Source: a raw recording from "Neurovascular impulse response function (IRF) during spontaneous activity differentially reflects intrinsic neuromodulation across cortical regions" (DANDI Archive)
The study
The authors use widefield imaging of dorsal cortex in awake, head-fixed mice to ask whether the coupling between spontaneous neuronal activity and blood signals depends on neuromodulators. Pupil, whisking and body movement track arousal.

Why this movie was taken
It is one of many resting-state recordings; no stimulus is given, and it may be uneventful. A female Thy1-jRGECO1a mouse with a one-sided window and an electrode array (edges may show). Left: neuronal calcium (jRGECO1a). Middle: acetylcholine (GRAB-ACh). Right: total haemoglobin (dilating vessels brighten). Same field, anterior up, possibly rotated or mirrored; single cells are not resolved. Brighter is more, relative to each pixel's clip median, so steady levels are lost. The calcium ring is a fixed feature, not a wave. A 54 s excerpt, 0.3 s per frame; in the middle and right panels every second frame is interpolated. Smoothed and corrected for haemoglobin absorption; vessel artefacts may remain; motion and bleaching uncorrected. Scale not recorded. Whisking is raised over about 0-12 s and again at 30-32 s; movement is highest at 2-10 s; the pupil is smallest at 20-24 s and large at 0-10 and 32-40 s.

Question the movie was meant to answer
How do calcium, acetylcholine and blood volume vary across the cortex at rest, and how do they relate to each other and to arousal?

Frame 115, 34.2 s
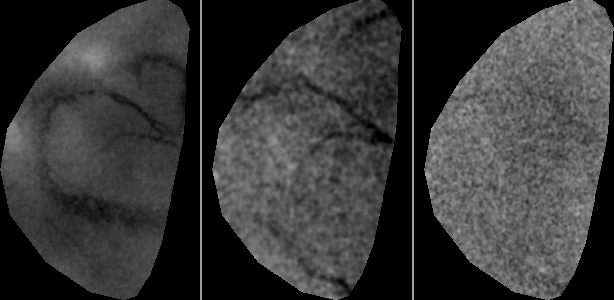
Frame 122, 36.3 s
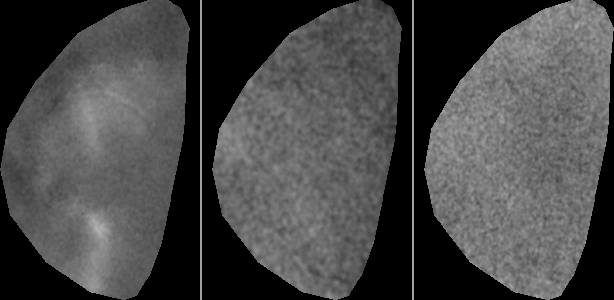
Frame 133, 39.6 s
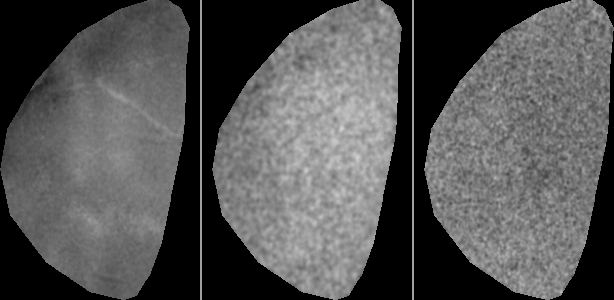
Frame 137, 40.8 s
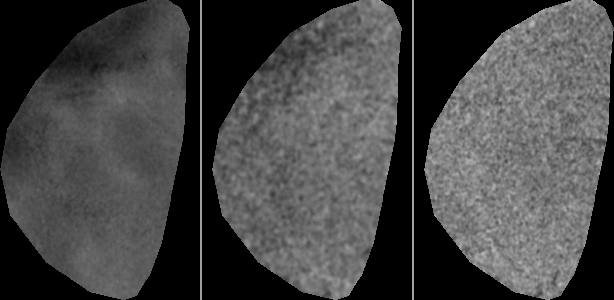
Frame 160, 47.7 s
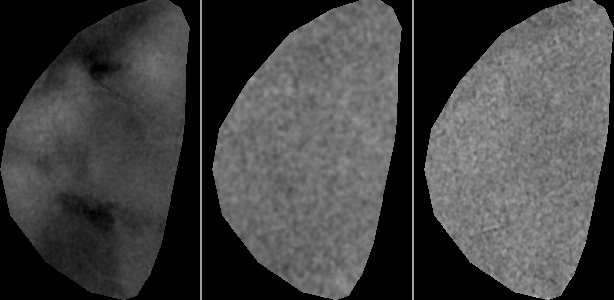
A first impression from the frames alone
Frontal focus goes low during lateral bursts, then fires just after them. Seen: the same small frontal spot flips sign. It is focally dark while lateral cortex is bright at 18.9, 28.5, 29.1, 41.4, 46.2 and 49.2 s. It is compactly bright at 30.6, 34.2, 35.4 and 44.7 s, often while lateral or ring cortex is dark. The notes give lateral then frontal order at 29.1 to 29.7, 44.1 to 44.7 and 51.3 to 51.6 s, a lag of about 0.3-0.6 s. Known: whisker sensory and motor cortex are strongly and reciprocally connected, but direct drive takes tens of milliseconds. Inference: this lag suggests suppression followed by rebound, or a slow sensory-to-motor/orofacial turn, more than simple feedforward drive. Counterexamples: at 32.4 and 52.2 s lateral cortex is bright without a frontal low. The dark spot sits on a vessel junction, so part of the sign flip may be vascular artefact.

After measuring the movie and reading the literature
Frontal spot does not fire after lateral bursts
A small frontal patch of mouse cortex flickers dark and bright at rest, and in this one clip it is dark somewhat more often than chance during bursts in lateral cortex, but it does not fire afterwards more than chance (full dark-then-bright sequence at 1 of 20 bursts) and none of five other movies shows either pattern reliably.

Three tests the claim needs could not be run: uncorrected fluorescence, brain-motion control and atlas or face-video alignment. Those that could be run went mostly against it.

The reader proposed that a frontal spot is suppressed while lateral cortex bursts, then fires 0.3-0.6 s later. The frames are real: the focus is 2.3-4.3% below its median at the six named lows and 2.4-4.3% above at the four highs. Lateral cortex off the ring is bright at five of the six lows. Tissue beside the vessel moves too; vessel pixels only sharpen the pattern. In the three two-window mice frontal activity is matched across hemispheres (r 0.77-0.91). I infer real frontal activity.

The second half of the claim fails. The low-then-high sequence occurs at 1 of 20 lateral peaks, as chance predicts, and later frontal highs at 7 of 20 (7.8 expected). Later highs are at chance with every detrending; the sequence reaches 4 of 19 with the shortest (p 0.06). Lagged correlation is nil at 0.3 and 0.6 s and stays small across 42 ROI pairs. An added coupling of 0.3 SD would have been found in 96% of trials; a weaker one could be missed.

The first half has weak support, in this clip only. The focus is low at 6 to 9 of 19 to 20 lateral peaks, 4 to 5 expected: best-of-four p 0.008 after 12 s, 0.055 for the whole clip. Yet mean correlation is near zero, since other bursts coincide with frontal highs. None of eight hemispheres in five other movies shows the excess, and the same mouse's second clip trends the other way. Subtracting the whole-field mean makes a striking dip, but medial and posterior cortex become more negative still: a product of the subtraction.

One hemisphere of rec_16137743 shows lateral leading frontal by 0.3 s and one of rec_16137894 more later highs; in each the other hemisphere does not.

Lateral cortex does have a partner: an anteromedial spot bright in the same frame (r 0.72 here; 0.54-0.65 in four of five other movies, 0.26 in the fifth). I infer whisker/face sensory and motor areas, as in earlier maps.

The nearest paper opened, PMC8285666, reports orofacial suppression after a whisker stimulus in trained mice. Nothing here establishes a resting version. The source paper was not found; its abstract is silent. Picking still frames from 54 s at 0.3 s sampling is enough to produce the apparent sequence. Cause and area identity are untested.

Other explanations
1. Real, simultaneous frontal lowering during lateral bursts. For: 6-9 lows at 19-20 peaks against 4.1-5.0 expected (best-of-four p 0.008 at 12-54 s). Against: whole-clip p 0.055; r 0.01 (p 0.97 at lag 0); 0 of 8 other hemispheres, and the same mouse trends the other way. The strong negative r after whole-field subtraction is not evidence: lateral versus focus -0.19 and anterior -0.25, but medial -0.37, posteromedial -0.48, posterior -0.36, all within -0.04 to 0.03 before subtraction. About 20% that a weak effect exists in this clip.

2. Rebound, or slow lateral-to-frontal turn at 0.3-0.6 s. For: 29.1 to 29.7 s; sequence 4/19 (p 0.06) at one detrending; isolated one-hemisphere results in rec_16137743 and rec_16137894. Against: later highs at chance, 1 of 20 at the main setting, opposite hemispheres do not agree. About 5%.

3. Vessel or absorption artefact. For: V shape, exaggerated there. Against: off-vessel tissue moves too. Explains the sharp outline of the low; as sole cause about 7%.

4. Brain motion. Not testable on the processed maps.

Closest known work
PMC8285666 (Esmaeili 2021), opened at passages, is the nearest. Same: wide-field calcium; whisker sensory excitation with brief suppression of orofacial sensorimotor cortex and later frontal activity. Differs: whisker stimulus and learned delayed licking (hit trials of expert mice). Left as new here: nothing established; only a weak, unreplicated excess of frontal lows at rest.

PMC5328594, opened at passages: spontaneous barrel-cortex spikes go with barrel and motor cortex calcium, in keeping with the lateral-anteromedial pair. No frontal low.

PMC5174115 (review), opened at passages: spontaneous slow activity follows sensory functional connections, mainly sleep or light anaesthesia.

PMC5648115, opened at passages: GCaMP functional connectivity after global signal regression, awake and anaesthetised; not this event order.

Abstract only: PMC4923135, global regression may create spurious negative correlations; PMC5938399, barrel cortex projects to whisker motor cortex.

PMC6608481 (Vanni and Murphy 2014): not openable; title seen in a check's reference list.

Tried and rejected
Whole-field subtraction: gives a strong frontal dip at lateral peaks (-1.9 at lag 0, 89% negative at off-ring peaks) but makes medial, posteromedial and posterior cortex more negative still.

Undetrended whole clip: positive r 0.14-0.25 (lags -0.6 to +0.3 s) from the shared movement-period rise; it vanishes at 12-54 s.

Measurements against my reading: the excess of frontal lows; the 4/19 sequence at sigma 3 (p 0.06); a late anterior-frontal rise at +0.9 s (p 0.02, one of many lags); the rec_16137743-left and rec_16137894-right results. Also, an earlier general statement that other movies are positively coupled is too broad: rec_16137731 right is 0.02 at lag 0.

Excerpting and processing: per-pixel clip-median subtraction makes 'dark' relative, and my result is unaffected by that constant. 0.3 s sampling of 10 Hz data can hide or alias fast order. The choice of 54 s and of still frames could produce the apparent sequence. Display clipping at -6% affects the vessel V (24% of the box at 18.9 s), not the focus in the frames checked. Haemoglobin and acetylcholine lags are coarse, since every second frame is interpolated. Not run because data were lacking: raw fluorescence, motion, atlas, face video, silencing.

